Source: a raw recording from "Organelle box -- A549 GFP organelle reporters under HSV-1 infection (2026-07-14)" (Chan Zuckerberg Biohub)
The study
Live A549 human lung adenocarcinoma cells, each well carrying one GFP-tagged organelle marker, are left uninfected or given mCherry-tagged herpes simplex virus 1 (HSV-1) at MOI 3 and imaged every 3 h on a spinning-disk confocal.

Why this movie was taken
It is one of 32 virus-treated fields (wells C5, D5) with this marker; 18 uninfected fields (A5, B5) are the controls. It was not chosen for what it shows. Four panels show one field: top left, GFP-tagged PNPLA2, a lipid-droplet marker (maximum projection, perhaps not spanning the cells' whole depth); top right, label-free phase, one plane; bottom left, the virus's mCherry, which fills infected cells, one plane; bottom right, Hoechst (DNA), one plane. There are 6 frames, at 0, 3, 6, 9, 12 and 15 h after virus addition; 0.351 µm per pixel. Cells can move, divide or detach unseen between frames. Fluorescence is reduced in size, with gamma 0.7 and fixed contrast; the brightest parts can saturate. Bleaching, drift and focus are not corrected.

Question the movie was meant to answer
Do the PNPLA2 signal, cell shape, nuclear DNA stain and viral mCherry change over 15 h after virus addition, and if so, when and in which cells?

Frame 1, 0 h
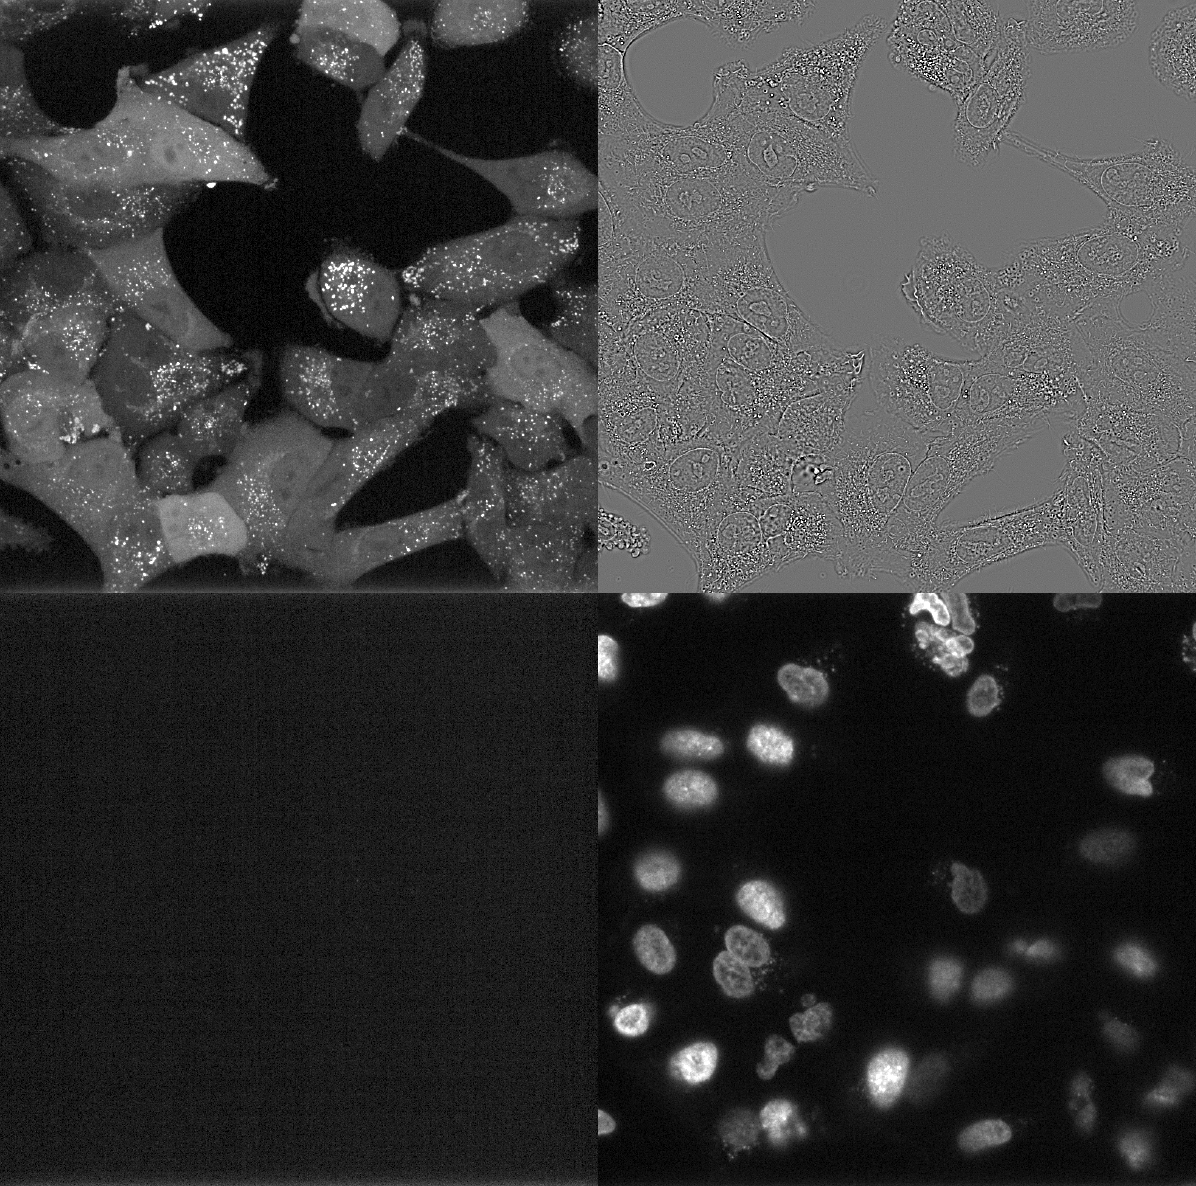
These A549 lung adenocarcinoma cells store neutral fat in lipid droplets, and PNPLA2 (also called ATGL) works at the droplet surface. From other work, it is the lipase that takes the first fatty acid off triglyceride, supplying fuel, membrane building blocks and signalling lipids. The GFP tag reports where PNPLA2 sits, not how active it is. HSV-1 carries its genome to the nucleus, where viral transcription and DNA replication are known to reorganise host chromatin, and the cell later often rounds up. The experiment asks whether the droplet pool, cell shape and nucleus change as viral mCherry appears.

At 0 h no cell shows mCherry above background, as expected before viral gene expression; this cannot tell us which cells have bound virus. Most cells are spread and adherent, with nucleoli visible in phase. PNPLA2 occupies many small puncta, probably droplets, over a diffuse pool whose level varies from cell to cell; one compact cell beside the open gap has especially crowded, bright puncta. Most nuclei are smooth ovals, but several are lobed or fragmented and a few stain very brightly, with small Hoechst specks beside some. These irregularities are present too early for viral replication to explain, so they form part of the baseline.

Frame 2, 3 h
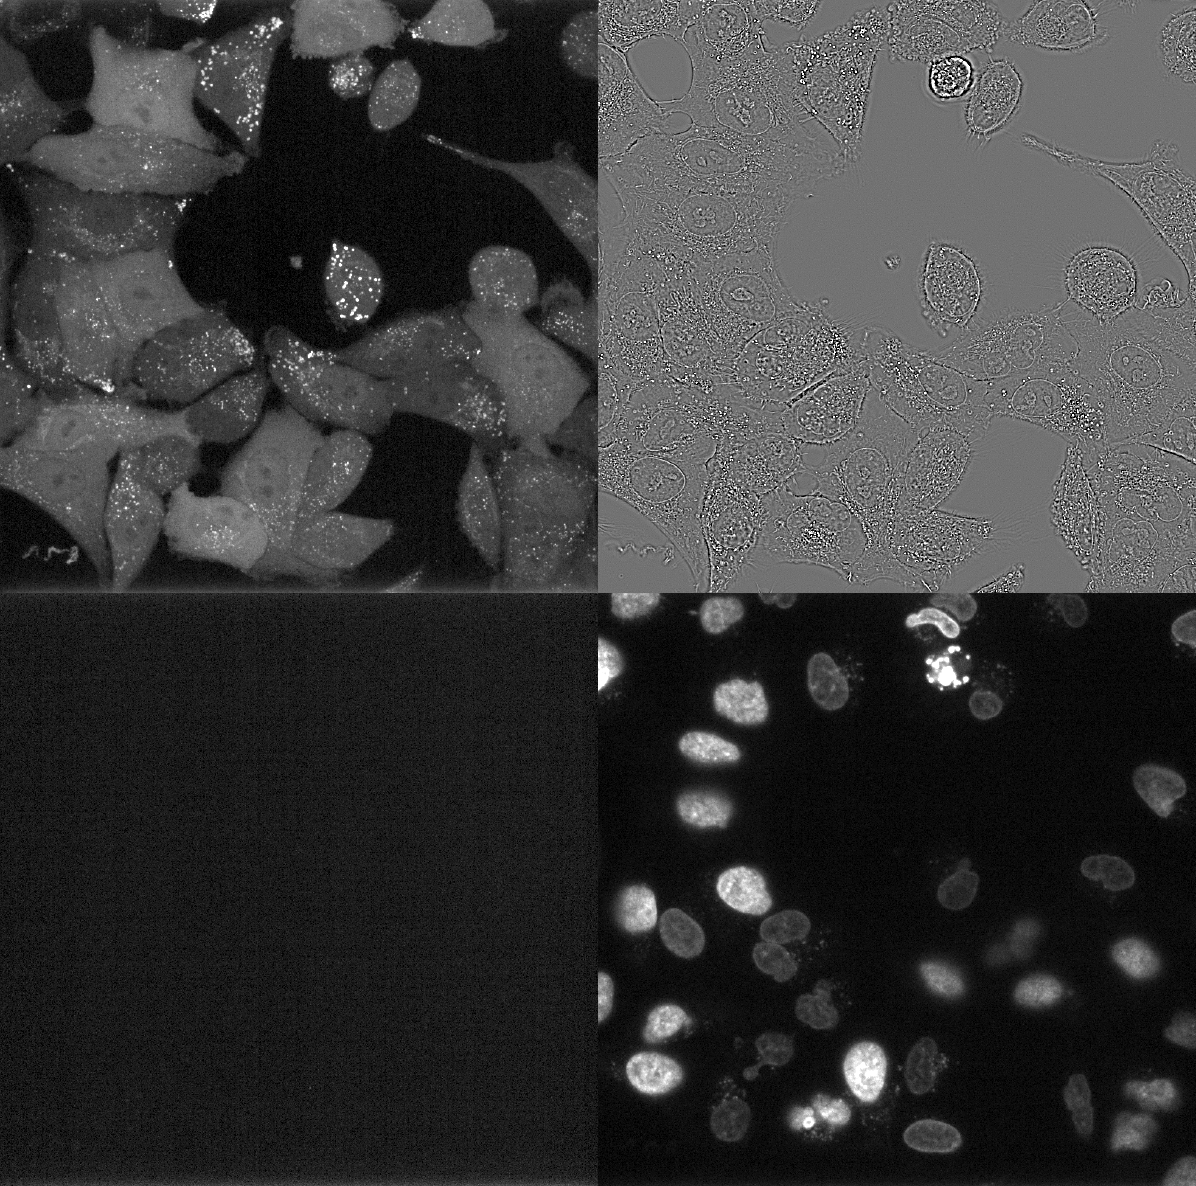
Viral gene expression is still undetectable at 3 h: no cell shows mCherry, although HSV-1 is known to start its immediate-early genes before a reporter becomes visible. Cells are nevertheless starting to draw in: the cell-covered area slips from about 65% to 62% of the field, whereas in uninfected fields it grows over the same interval, so the early retraction goes with virus addition.

One cell that already had a lobed, fragmented nucleus has shrunk into a sphere, its DNA gathered into intensely stained globules. This looks more like apoptotic nuclear breakdown than mitosis; its abnormal starting nucleus makes prior damage a likely contributor, though the virus cannot be excluded.

A cell on the right side of the gap has rounded without condensing its chromatin, so it is probably losing adhesion rather than dividing; its Hoechst is slightly stronger at the nuclear edge, but its nucleus was out of focus at 0 h. The long-tailed cell has lost contact with its neighbour, now a compact oval.

PNPLA2 puncta look sparser in many spread cells. Uninfected fields lose puncta signal about as strongly in their first 3 h, so this is not evidence of virus-driven lipolysis; medium, focus or bleaching could all contribute. The compact cell beside the gap keeps bright, now more separated puncta. Many dim nuclei stain more weakly while others stay bright; uninfected fields also hold both kinds, so the split itself needs no virus.

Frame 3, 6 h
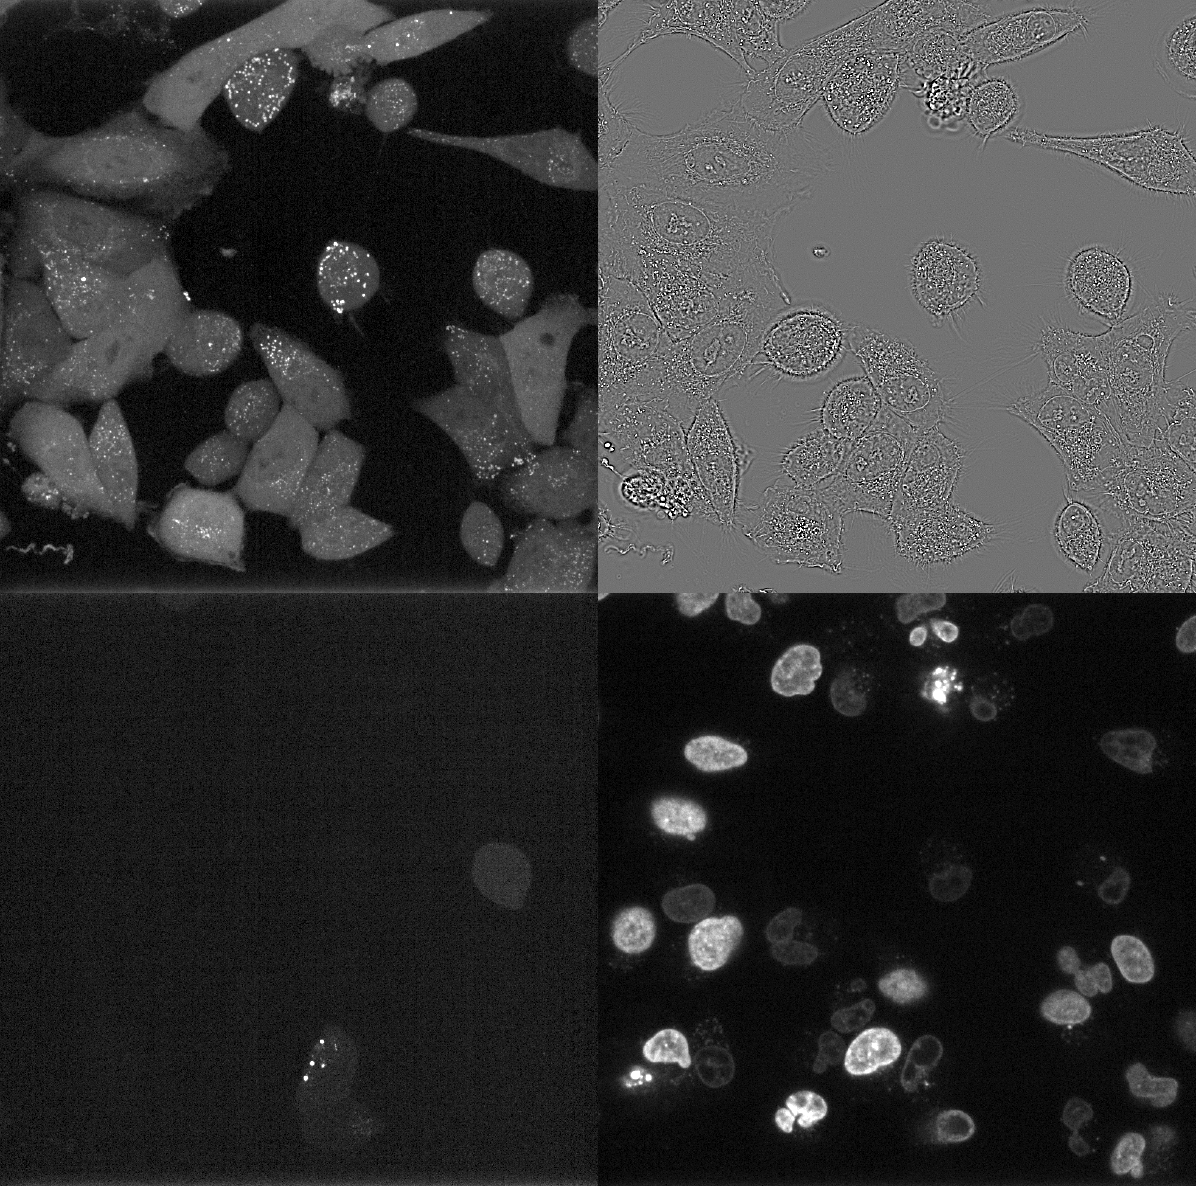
Viral gene expression has now become visible, and only in some cells. The cell right of the gap that had rounded by 3 h now carries faint, diffuse mCherry, so its early adhesion loss may well have been infection-related. Two neighbours in the lower cluster and a cell cut by the upper field edge are also weakly positive; one of the lower pair has bright mCherry spots that could be reporter aggregates or endosomal material.

The rounded cell and the lower pair have nuclei stained as thin rims around a dim interior. HSV-1 replication compartments are known to push host chromatin to the nuclear edge, from about 4 h in Vero cells (PMC6832731), which probably explains this, though one optical plane cannot show compartments. The compact oval cell in the top cluster and, less clearly, the long-tailed cell have dim-centred nuclei without reporter, probably an earlier stage.

Contraction is far wider than mCherry: cells now cover about 48% of the field, down from 62%, while uninfected cells stay spread. The gap cell, the puncta-rich triangular cell and a binucleate cell at left are compact without detectable reporter. Their nuclei are dim, whereas most bright-nucleus cells remain spread; infection below detection could explain this.

The dying cell has blebbed apart, and an mCherry-negative cell at lower left now shows similar apoptosis-like DNA globules. Rounded cells keep PNPLA2 puncta, so droplets are not simply lost; crowding by contraction complicates comparison.

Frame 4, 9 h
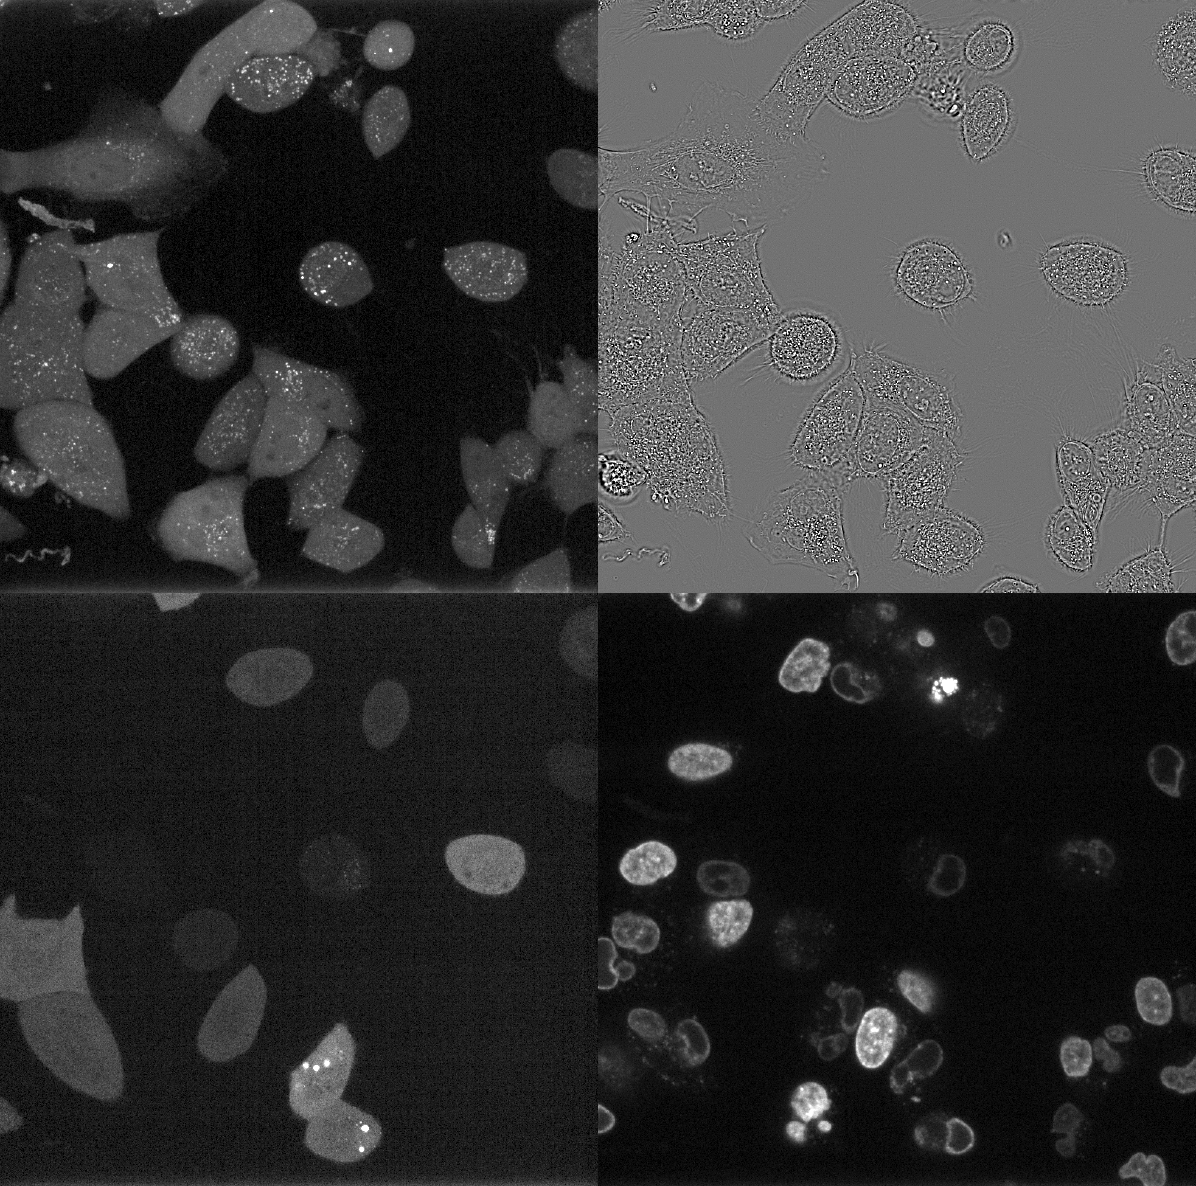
Viral gene expression has spread through much of the field and strengthened in the first positive cells: mCherry now fills roughly 40% of the cell-covered area. The cell right of the gap and both lower-cluster cells are about equally bright, the latter with bright spots. The three cells that were compact without reporter at 6 h are now positive, which supports infection below detection then. This looks like asynchronous expression from the initial inoculum, though new transmission cannot be excluded.

Several positive cells, including the puncta-rich one and probably the former long-tailed cell, have nuclei thinned to a rim of Hoechst, consistent with growing replication compartments displacing chromatin. Most bright, evenly stained nuclei lie in mCherry-negative cells. They were already bright at 3 h, and uninfected fields also mix bright and dim nuclei, so dimness may partly mark a cell's starting state as well as viral loss of stain from the interior.

Rounding and reporter remain only loosely coupled: positive cells at left stay spread, whereas the lower-right cluster retracts without visible mCherry. PNPLA2 puncta persist in strongly positive cells, so infection has not obviously cleared the droplets.

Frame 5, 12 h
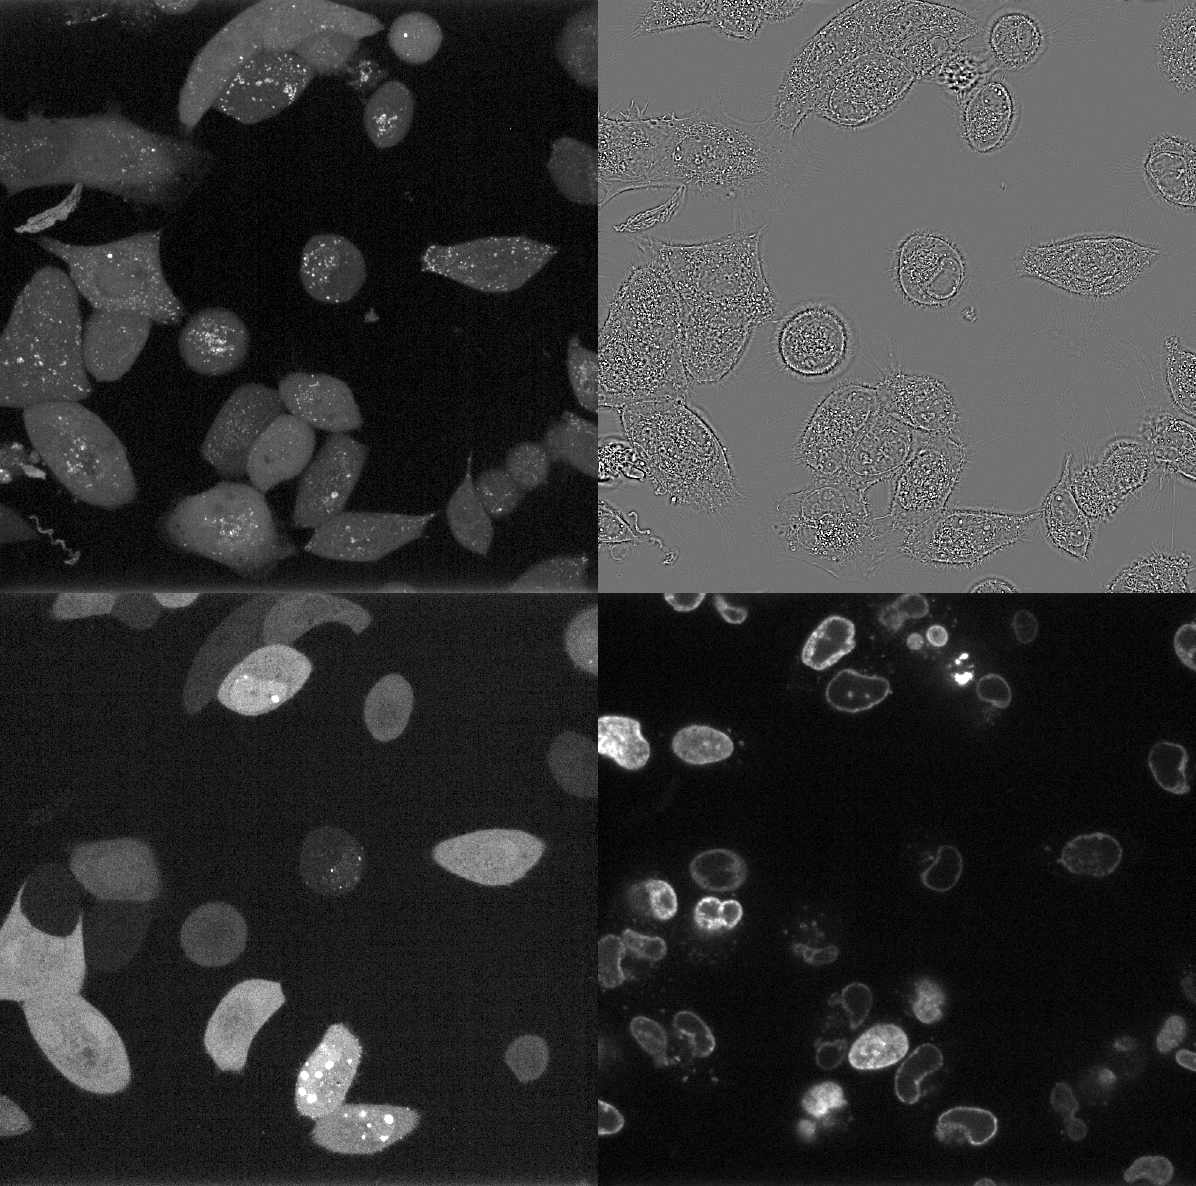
Viral gene expression is strengthening and still recruiting cells: the puncta-rich cell in the top cluster goes from weak to strong mCherry, its elongated neighbours turn positive, and so does one cell in the retracting lower-right cluster. At left one spread cell becomes clearly positive and two beside it turn faintly positive. The round gap cell rises only slightly, so expression levels differ widely between cells.

Chromatin displacement is advancing with it. One filled nucleus in the top cluster is now a hollow rim, and the puncta-rich cell's crescent has opened into a large oval, probably as replication compartments expand. The two faint left cells, whose nuclei were bright and filled at 9 h, now also show hollowing, one of them as two adjoining rings. Hollowing and the first weak reporter thus appear in the same interval there. Large spread mCherry-negative cells keep bright, filled nuclei.

Rounding is not one-way: the strongly positive cell right of the gap and the lowest positive cell of the lower cluster have stretched into spindles, so adhesion and cytoskeletal pulling persist.

PNPLA2 puncta persist but gather to one side in several positive cells, perhaps because enlarged nuclei or altered microtubules redistribute droplets.

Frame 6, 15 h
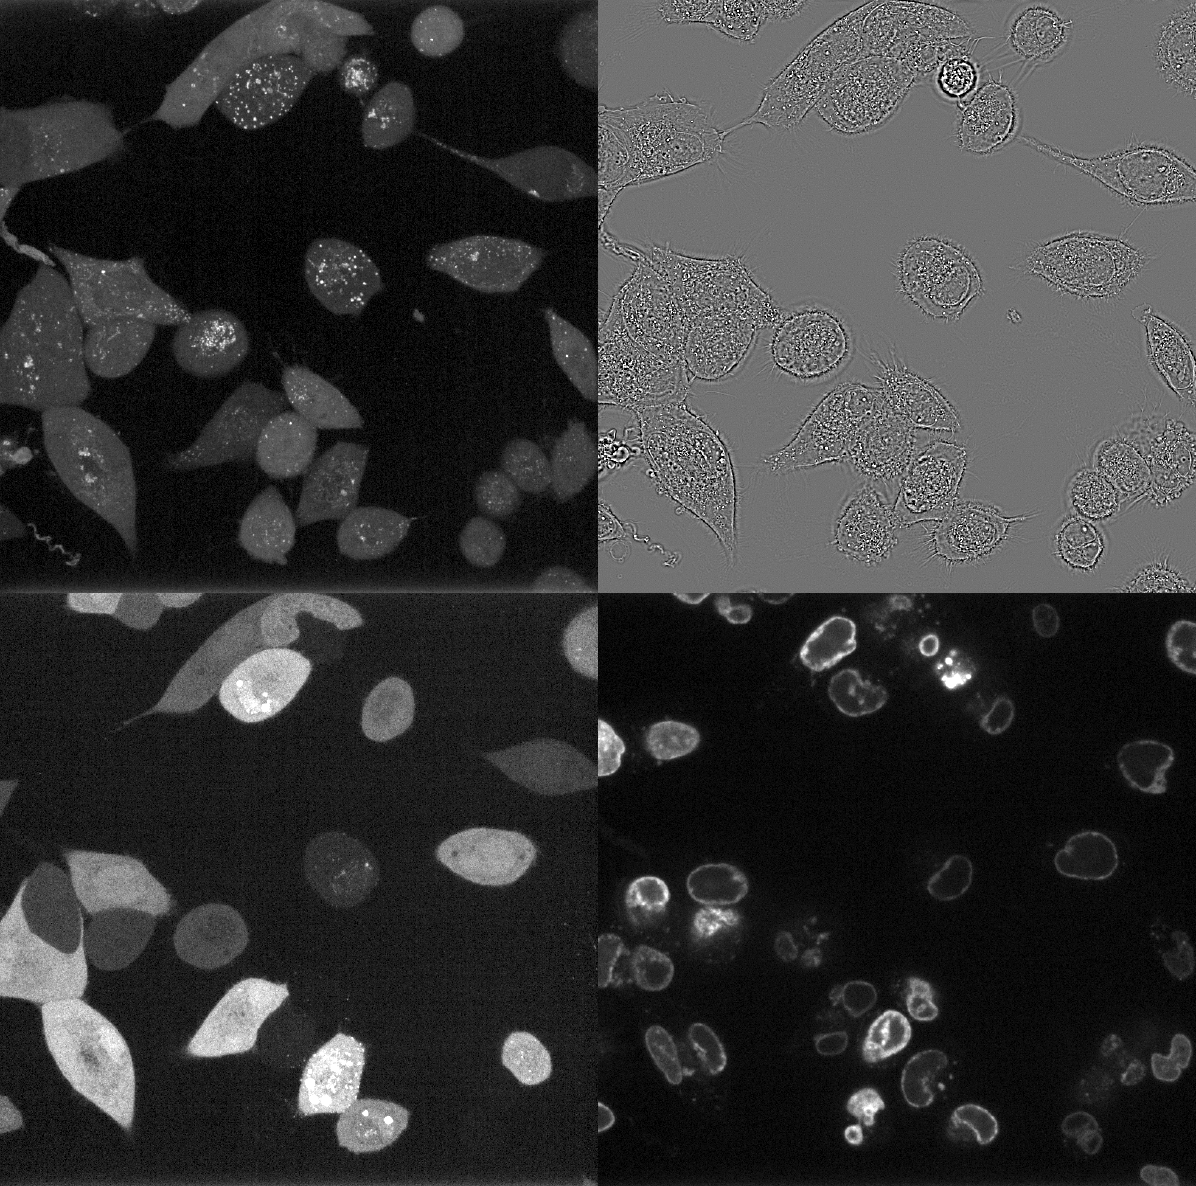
Viral gene expression is still rising and reaching late starters; mCherry now fills most of the cell-covered area. It strengthens in the elongated top pair, the upper of the spread left cells and one lower-right cell, which gains small bright spots. The two faint left cells have brightened. A rounded cell in the lower cluster and a small one in the top cluster turn faintly positive. The lower-cluster cell's nucleus was filled at 12 h and is now hollow, so its chromatin displacement and first reporter appear together at this 3 h spacing. The upper-left spread cells stay negative with filled nuclei.

The lowest broad cell has retracted without visible mCherry. Its bright DNA is still in separate lumps, as it was at 6 and 9 h, so the lumps do not date its retraction; stress is as plausible as infection. One lower-right spindle cell has rounded while two right-edge cells have elongated, so adhesion changes remain cell-specific.

PNPLA2 puncta have redispersed in the gap cell and the puncta-rich top cell, so the one-sided gathering at 12 h was not a lasting state there; the round left cell keeps its cluster. Droplets evidently persist through strong viral expression, though lipolysis itself is not measured.

